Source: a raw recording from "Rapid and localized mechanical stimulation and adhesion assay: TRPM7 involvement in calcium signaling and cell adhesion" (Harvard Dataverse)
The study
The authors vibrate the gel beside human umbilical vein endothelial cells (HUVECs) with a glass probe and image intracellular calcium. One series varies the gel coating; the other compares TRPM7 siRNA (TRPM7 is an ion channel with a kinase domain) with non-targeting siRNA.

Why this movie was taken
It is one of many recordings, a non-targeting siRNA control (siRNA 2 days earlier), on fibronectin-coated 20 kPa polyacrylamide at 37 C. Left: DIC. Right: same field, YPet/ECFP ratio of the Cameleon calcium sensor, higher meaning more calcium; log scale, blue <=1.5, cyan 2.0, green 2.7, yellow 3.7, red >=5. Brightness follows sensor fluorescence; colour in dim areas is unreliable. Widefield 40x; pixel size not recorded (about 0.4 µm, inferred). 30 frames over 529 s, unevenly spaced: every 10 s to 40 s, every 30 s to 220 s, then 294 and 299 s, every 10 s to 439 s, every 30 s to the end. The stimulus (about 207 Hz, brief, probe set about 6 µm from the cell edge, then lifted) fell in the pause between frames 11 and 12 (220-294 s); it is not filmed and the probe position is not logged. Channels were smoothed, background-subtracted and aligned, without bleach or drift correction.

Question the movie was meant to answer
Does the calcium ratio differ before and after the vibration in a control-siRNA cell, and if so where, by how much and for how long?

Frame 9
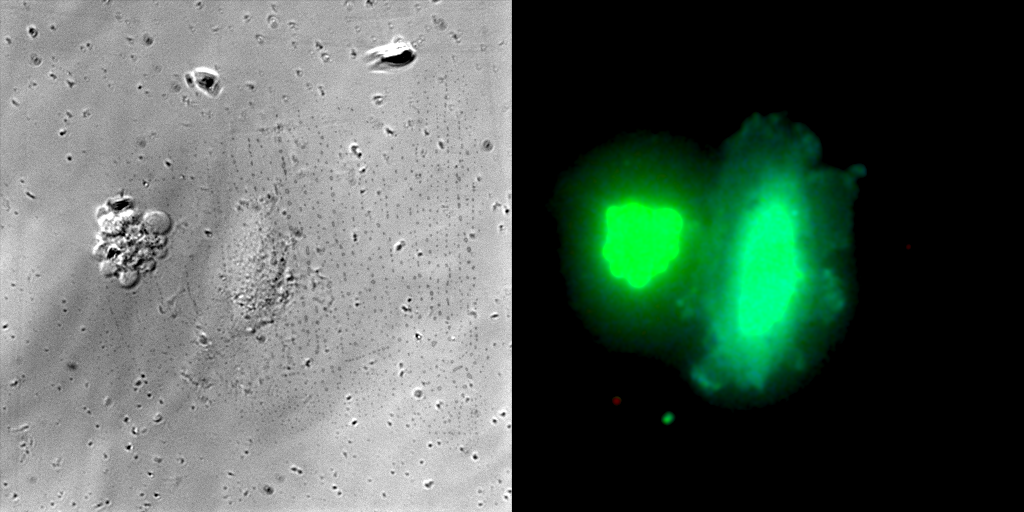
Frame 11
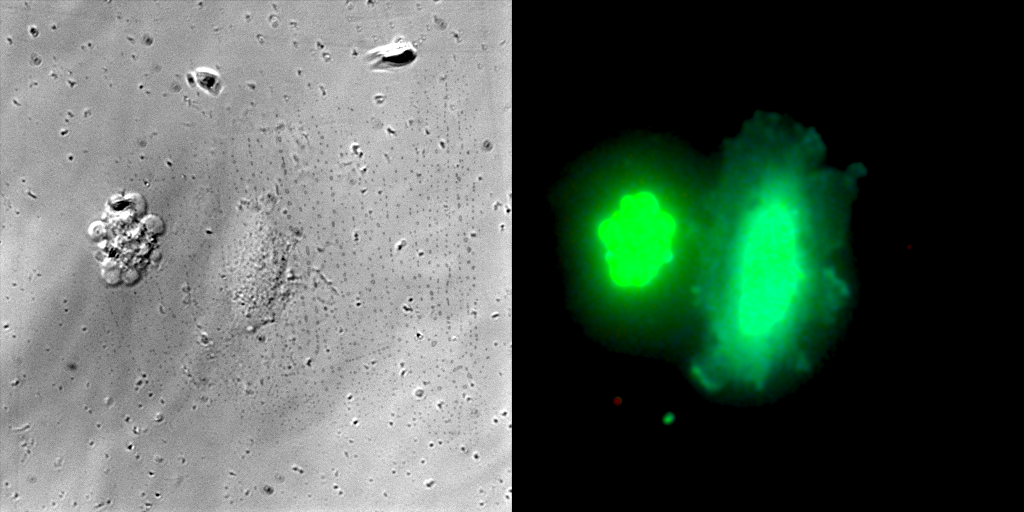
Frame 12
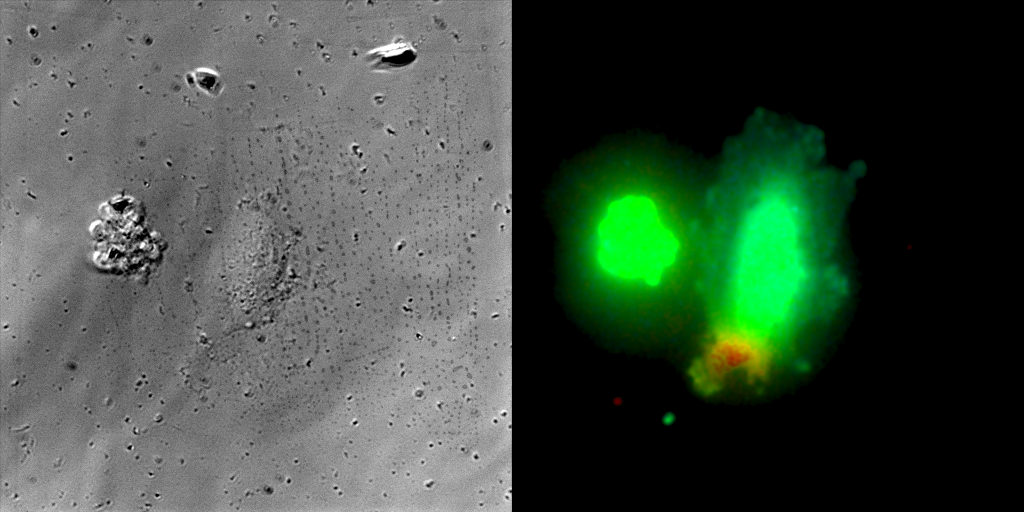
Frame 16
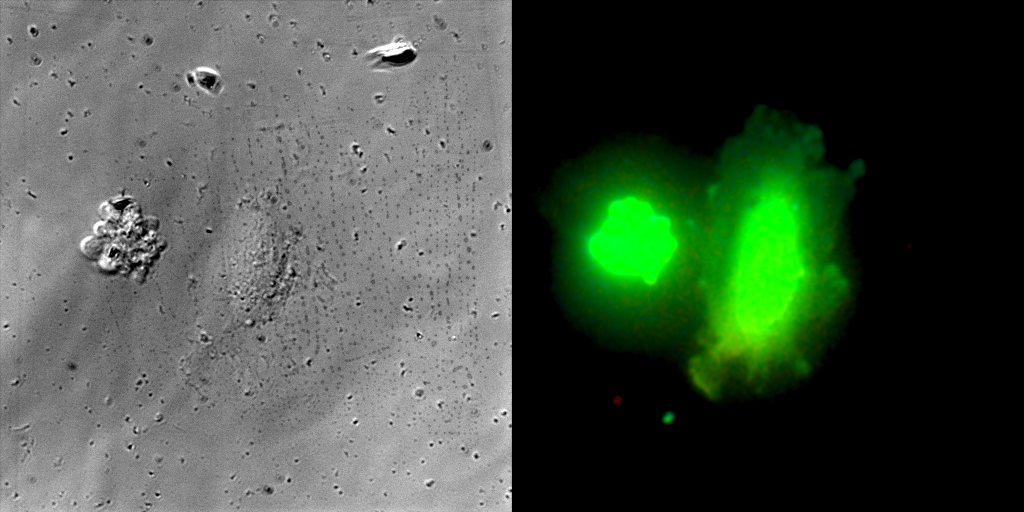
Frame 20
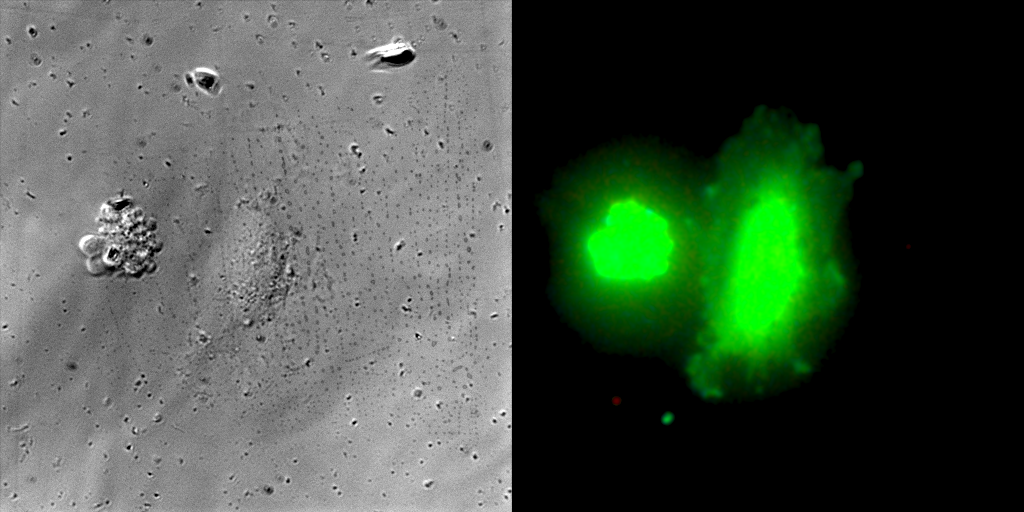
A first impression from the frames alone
The lobe fills after the core and then holds the highest ratio while the core drains. Seen: at 294 s by the schedule the core reads about 4.0-4.4 and the lobe about 3.3. At 299 s the lobe has reached 4.2-4.5. At 309 s the lobe is still the hottest place while the core has begun to fall toward the body. Inference: the lobe may have received diffusing calcium through a short path, or it may have opened its own channels or stores a few seconds later. A lobe ending above its supplier is hard to get from diffusion down a gradient alone. It would need either local entry in the lobe or a core that was higher still between the frames. The lobe is thin and dim, so its exact ratio is less secure than the order of events.

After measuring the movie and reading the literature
Growing cell lobe fills with calcium slightly later
In one blood-vessel cell, after one nearby vibration, a recently grown lobe reached a high calcium reading about 5 seconds after its neighbouring region and read higher than it in a single frame; whether the lobe had its own calcium source could not be determined.

The evidence is one cell and one stimulus, and none of five other movies repeats it. The lobe's own source, the interesting possibility, could not be tested: there is no calcium-free recording of this event, no raw two-channel data and only 5-10 s sampling.

What is seen: two parts of the vibrated end respond at different times. At 294 s a core at the edge of the thick body reads 4.31 and the thin lobe beside it 3.27. At 299 s they tie (4.33 and 4.30). At 309 s the core reads 3.70 and the lobe 4.07; at 319 s they tie again. The 309 s difference is +0.39 (bootstrap 0.29 to 0.50). So the lobe is late, but clearly above the core in one frame only. It was a protrusion already growing before the stimulus, stable in position across the key frames.

The first reader thought diffusion could hardly leave a lobe above its supplier. A lagging dead-end compartment can do so when its supplier drains first. What redistribution alone does not do is fill the lobe from the 294 s map: simulation reaches at most 3.6, and whole-cell excess signal rose 52% by 299 s. A source was probably still active, or the sensor still catching up.

Where that source lay is undecided. On uncorrected ratios a lobe source fits better than supply from the core (chi 14, or 2 if held to 309 s, against 26), partly because the lobe is clamped to data. A finger beside the core did not fill, which also favours something specific to the lobe. With one assumed correction for haze from the bright body, core supply and lobe source are close (chi 4 and 3), but with doubled errors, a diffusion coefficient at the edge of the grid, too much calcium in the finger and too little in the lobe at 309 s.

Projection and processing could have produced part of this. Widefield haze of 35-80 of 137 units at the core would erase the 309 s excess, although the haze map modelled left the lobe slightly higher. Sequential channels (usually 5 s or more per set) could distort the 294 s ratio. Files are smoothed and colour-coded.

In the other movies later rises go toward the body, or the hot end decays, or the response is weak; the two with inward spread are heavily clipped.

The nearest opened paper (PMC3203865) explains local-to-global spread by influx followed by IP3-driven store release. What is left is the fine order in one cell: a new case of known local entry and spread, with an independent lobe source possible but undemonstrated.

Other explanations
1. The lobe opened its own channels or stores a few seconds after the core. About 20-25%. For: lobe-source models fit uncorrected ratios better, and the finger beside the core did not fill. Against: their advantage nearly vanishes with one assumed haze correction, part of it is built in by clamping, and 0 of 5 other movies repeat it. Deciding tests (calcium-free medium, blockers, fast imaging) cannot be run here.

2. Optical dilution or a sensor plateau creates the lobe's excess over the core at 309 s. About 15-20% as main cause. For: the core lies beside a display-saturated body; a haze of 35-80 of 137 units equalises them; both regions top out near 4.3-4.45. Against: the haze correction actually modelled still left the lobe higher (4.38 against 4.23), and haze alone does not readily explain the lobe's 1.03 rise in 5 s.

3. Channel-sequential imaging. The paper says filter changes and exposures limit it to usually 5 s or more per set, so the 294 s ratio could mix two moments and exaggerate the delay. Under 10%. The 309 s order is less exposed.

4. Motion or a change in lobe shape between channels. Under 5%: shift 0.1 px or less and both lobe parts agree.

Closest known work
Nearest opened paper: PMC3203865 (keyword passages; same group, 2011). HUVECs on vibrated gels, same kind of sensor. Influx through stretch-activated channels followed by PLC/IP3 and ER release makes responses global; blocking ER release or PLC leaves mainly local ones. Same: local start, then spread. Differs: scored in thirds of the cell as global or local. What is left as new is only the fine order in one cell: a growing peripheral lobe rising about 5 s after the adjacent core and reading above it in one frame.

PMC4422584 (opened; source paper): same assay, local transient near the probe; no core-to-lobe order found in the text read.

PMC4337650 (keyword passages): force-induced influx and ER release have different delays (about 20 s and about 100 s) in human mesenchymal stem cells. Differs: tweezers, other cell, tens of seconds rather than 5 s.

PMC4421034 (search opening only, not opened): review of local calcium pulses near the leading edge. Same: calcium local to protrusions. Differs: migration, not probe vibration.

PMC3531288 (search opening only, not opened): calcium waves between endothelial cells after mechanical stimulation; intercellular.

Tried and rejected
- Diffusion from the 294 s map with no further source: rejected, lobe 3.6 at most.
- Hidden higher core peak between frames: improves the lobe fit on uncorrected data but overfills the finger; not excluded.
- Colour clipping in the lobe and core ROIs: none.
- Registration drift: small.
- Repeat of a distal late lobe in five movies: none found; the same search recovers the main-movie lobe (1104 px at 191,380).
- Raw photon-noise test: cannot be run, the files are smoothed 8-bit colour; block bootstrap used instead.
- Haze level: not measurable here; one assumed haze map was modelled and a range of levels scanned.

